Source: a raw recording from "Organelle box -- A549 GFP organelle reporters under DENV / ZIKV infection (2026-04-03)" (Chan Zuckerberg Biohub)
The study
Live A549 human lung adenocarcinoma cells, each well carrying one GFP-tagged organelle marker, were imaged in 3D on a spinning-disk confocal in two uninfected wells, a dengue-virus well and a Zika-virus well.

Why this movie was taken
It is one of 9 fields filmed in dengue well C6 for this marker, in a collection allowing comparison of organelles across conditions; it was not chosen for what it shows. Left panel: GFP-tagged MAP1LC3B, a marker for autophagosomes, as a maximum projection that may not span the whole cell depth, shown with gamma 0.7; the brightest parts can saturate. Right panel: label-free phase of the same field, one plane. Scale 0.352 µm per pixel. Only 4 frames, at 0, 6, 12 and 18 h after the first; filming began a few hours after virus was added, exact delay and dose not given. No channel reports which cells are infected. Cells can move, divide or detach unseen between frames. Contrast is fixed; bleaching, drift and focus are not corrected. Fields of one well may overlap and are not independent replicates.

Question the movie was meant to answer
Do the distribution and brightness of GFP-MAP1LC3B, and the appearance of the cells in phase, change over 18 h in a dengue-virus-treated well, and if so, how and in which cells?

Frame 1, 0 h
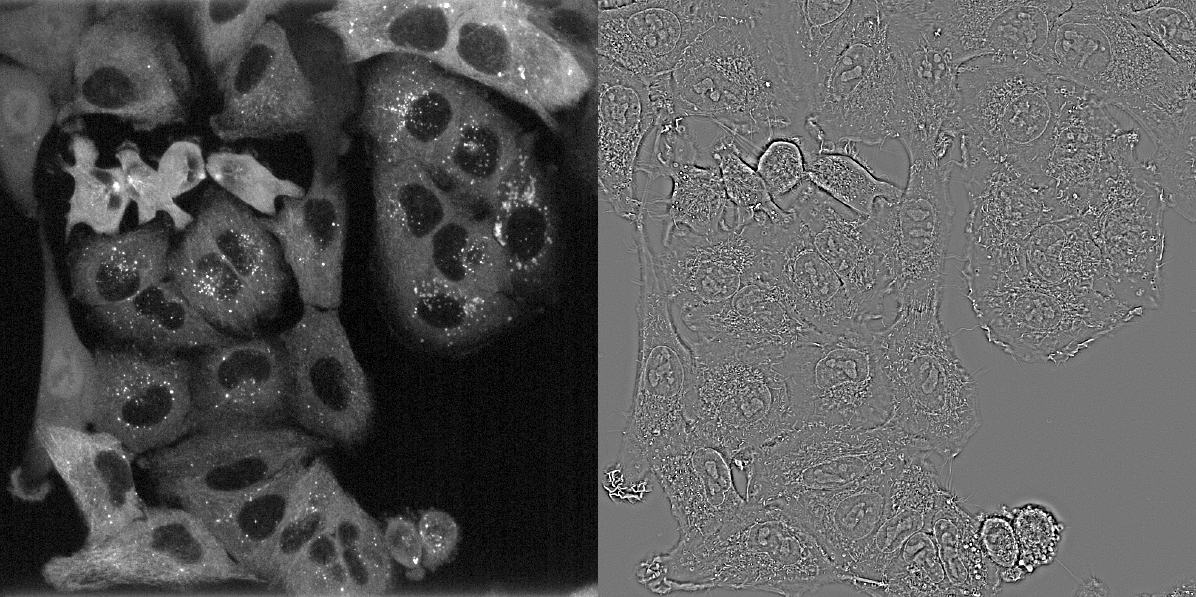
MAP1LC3B (LC3B) reports autophagy, the pathway by which A549 cells enclose cytoplasm in double membranes and deliver it to lysosomes. Unlipidated LC3B is diffuse; when coupled to phosphatidylethanolamine it coats forming autophagosomes and appears as puncta. Because acidic lysosomes quench GFP and degrade LC3B, puncta reflect the balance of formation and clearance, and more puncta could mean induction or a block. In other work, dengue starts autophagic flux early, inhibits it late, and brings autophagosomes to lipid droplets and ER [PMC9294600]. This movie asks whether LC3B and cell shape change as infection proceeds, though nothing marks which cells are infected.

At the start, hours after virus addition, the cells already differ. Most are flat and spread, with intact nuclei and nucleoli in phase, and their nuclei exclude most LC3B. Puncta gather around the nuclei in the large rounded island and several central cells, consistent with autophagosomes collecting near the microtubule-organizing centre; puncta over nuclei probably lie above or below them. Other cells hold mostly diffuse LC3B. A contracted, spiky group has intense diffuse signal and few distinct puncta, perhaps from higher expression or from thicker, shrunken cytoplasm. Two rounded, blebbing cells pressed together at the lower edge could be stressed, or a pair that has just divided. Without an earlier frame, none of this can be attributed to dengue.

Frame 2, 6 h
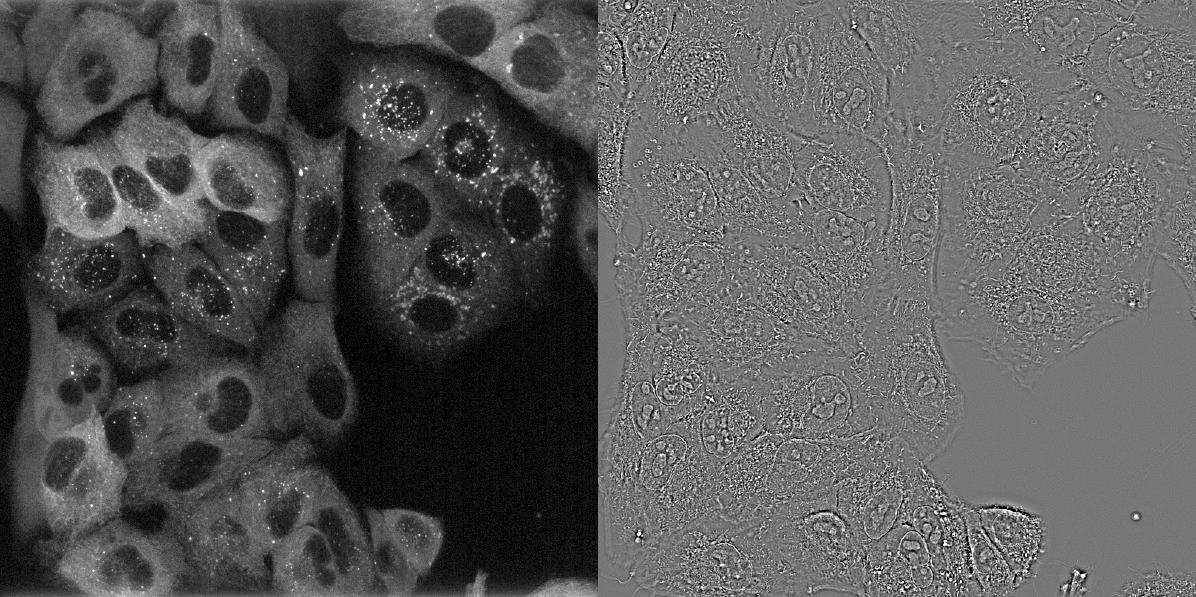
The contracted A549 cells have recovered rather than died: four flat, joined cells with intact nuclei now occupy the gap where the spiky group stood. A pair of spread cells with clear nuclei also lies where the two rounded cells were. If these are the same cells, both groups may have been respreading after division, though recovery from stress is possible.

As the spiky group flattened over at least 1.7 times its former area, its diffuse LC3B dimmed, as expected when cytoplasm thins, although turnover or bleaching could contribute. Fine puncta are now visible in these cells, either newly formed or no longer masked by the diffuse signal.

The neighbouring central cells have moved apart, and their puncta are more scattered and carry less signal per area. The large island has kept its perinuclear puncta, with a modest gain that is clearest in its upper cells, so its autophagosome pattern persists while its edge flattens. One left-hand cell has several small round LC3B-poor bodies that match rimmed, nucleolus-containing outlines in phase, so its nucleus is lobed or fragmented rather than displaced by vacuoles. No uniform, field-wide LC3B response has appeared.

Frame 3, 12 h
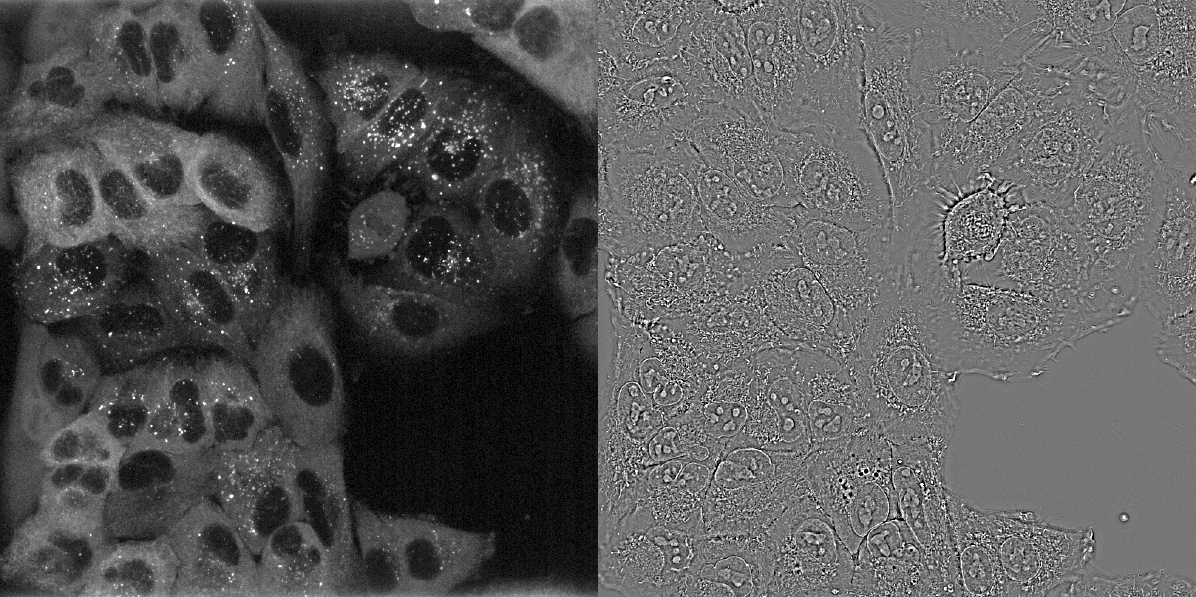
Autophagosome-like LC3B puncta have built up in a subset of A549 cells. The clearest gain is in a group of nuclei left of centre that was nearly free of puncta at 6 h and now has bright ones around each nucleus. In the dim central cells below the four joined ones, puncta are brighter than at 6 h and gather beside the nuclei, though only back to about their 0 h level; the island's upper cells also gain. The four joined cells keep strong diffuse LC3B with few puncta, so the response still differs cell by cell. Formation may have risen or lysosomal clearance slowed; dengue is possible, but so are crowding, nutrient depletion and fusion of smaller vesicles.

A lower cell with added puncta shows the first small, round, clear vacuoles in phase.

The cells are still dividing. One island cell has pulled in, leaving retraction fibres and a gap beside it; only a small, ill-defined LC3B-poor patch remains at its centre, consistent with condensed chromosomes after nuclear-envelope breakdown, though dying is not excluded. The island's uppermost cell has probably divided, since two nuclei now flank a new border, and similar pairs stand where a top-left cell and a bright left-hand cell each had one nucleus. Both apparent daughters of the bright cell have nuclei in several parts, suggesting faulty segregation. The earlier multi-lobed left-hand nucleus persists.

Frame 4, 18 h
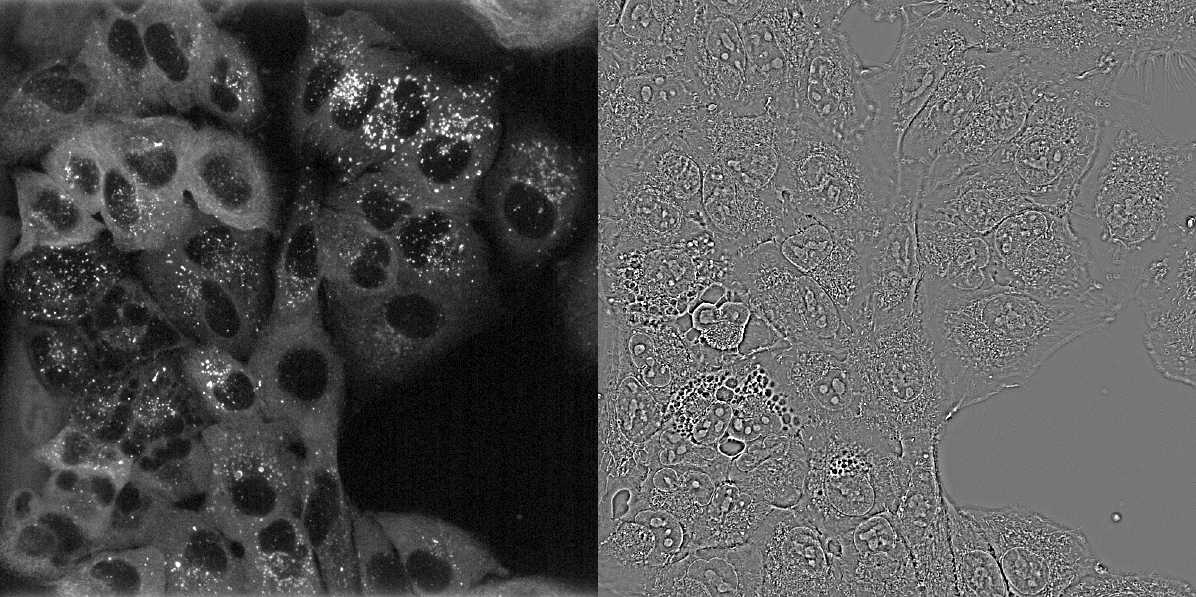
Several A549 cells left of centre have filled with vacuoles, the clearest change in cell condition so far. In phase, sharply outlined compartments, mostly 1.5–2 µm wide with a few of 6–12 µm, crowd around still-visible nuclei where only fine granules showed at 12 h. They look clear where dense nucleoli look bright, suggesting fluid rather than lipid. One of these cells has drawn its cytoplasm into a compact body around a bilobed nucleus, ringed by the largest compartments, so it may be the most damaged. Matching LC3B-poor holes, with puncta between them, argue against giant autophagosomes; swollen ER or endolysosomes are likelier. Zika can cause ER-derived vacuolation [PMC6971992], so late dengue infection is plausible but unproven here. The lower cell already vacuolated at 12 h has packed its vacuoles into a denser cluster, with one LC3B-ringed body of about 3 µm at its edge.

LC3B puncta have meanwhile become brighter and denser in the island, where total punctate signal has about doubled since 12 h, chiefly in its upper cells; several joined cells that were mostly diffuse now carry puncta. Autophagosomes are therefore accumulating in more cells, through increased formation or slower clearance. The island cells lack obvious vacuoles, so puncta and vacuolation need not occur together.

Two smaller nuclei where the retracted island cell stood support mitosis. Another island cell has separated at the edge, remaining spread and punctate.

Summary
A549 cells enclose cytoplasm in autophagosomes and clear it through lysosomes. LC3B is diffuse until lipidated onto these membranes, so puncta show the balance between formation and clearance. At 0 h, perinuclear puncta were already prominent in the island and some central cells, while other cells held mostly diffuse LC3B. By 6 h the contracted spiky cells had probably become four flat, joined cells, and their diffuse signal dimmed as they spread. By 12 h puncta had strengthened in some left-of-centre, lower and island cells; one lower cell contained vacuoles, one island cell had retracted, probably for mitosis, and paired nuclei suggested divisions elsewhere. By 18 h puncta were dense in the upper island and had appeared in several joined cells, while a left-of-centre group had filled with LC3B-poor vacuoles, mostly 1.5–2 µm wide, around visible nuclei. Autophagosome-like structures therefore accumulated unevenly, and vacuolation came late in a subset. Throughout, most cells stayed attached and spread, so widespread death was not seen.

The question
This movie answers the descriptive question. Bright puncta per cell area changed little over the field from 0 to 12 h, despite gains in single cells, then rose about 1.7-fold by 18 h, most strongly in the upper island. Diffuse LC3B fell by about a fifth over 18 h, most of it after 12 h; the joined cells dimmed with spreading and kept dimming afterwards. Conversion to puncta, dilution by growth or bleaching could contribute. In phase, one lower cell was vacuolated at 12 h and a left-of-centre group at 18 h; other cells looked largely unchanged.

Puncta gain is not specific to virus: among three uninfected fields it rose clearly in one and stayed level or fell in two, while a second dengue field rose. Dense vacuole clusters were not found in flat cells of the uninfected fields, apart from one cell with a few vacuoles at 0 h, but occurred in the second dengue field at 12 h; a Zika field had a cell beside large clear compartments at 18 h. Vacuolation is thus the better candidate for a viral effect, but with few, non-independent fields and no infection marker dengue cannot be assigned as the cause, and crowding, nutrient loss or imaging stress remain possible. Six-hour gaps and cell movement limit tracking.

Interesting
1. Vacuoles filled cells where nearly puncta-free cells had become punctate by 12 h, but the strongly punctate island had none. Autophagosome accumulation may accompany vacuolation without being sufficient for it. Confidence in the mismatch is high, in any link low. Frequent imaging with ER and LAMP1 markers, then dengue NS3 staining, would identify the vacuoles and infected cells; ATG5 or ATG7 knockout would test dependence on autophagy.

2. The four joined cells shared strong diffuse LC3B, showed only fine puncta at 6 h, and gained clear ones late. They may be related cells with inherited high reporter expression, or have lower autophagic activity. Confidence in the shared pattern is high, in kinship low. Lineage tracking, endogenous LC3B staining and bafilomycin-based flux measurements would separate these.

3. A left-hand cell kept a multi-lobed nucleus while attached, and two apparent daughters of a bright neighbour had nuclei in several parts at 12 h, suggesting faulty mitosis rather than apoptosis. Lobed nuclei also occur in uninfected fields from 0 h, so they are probably a trait of this line rather than a dengue effect. Confidence is moderate. H2B imaging and lamin staining would test their origin.

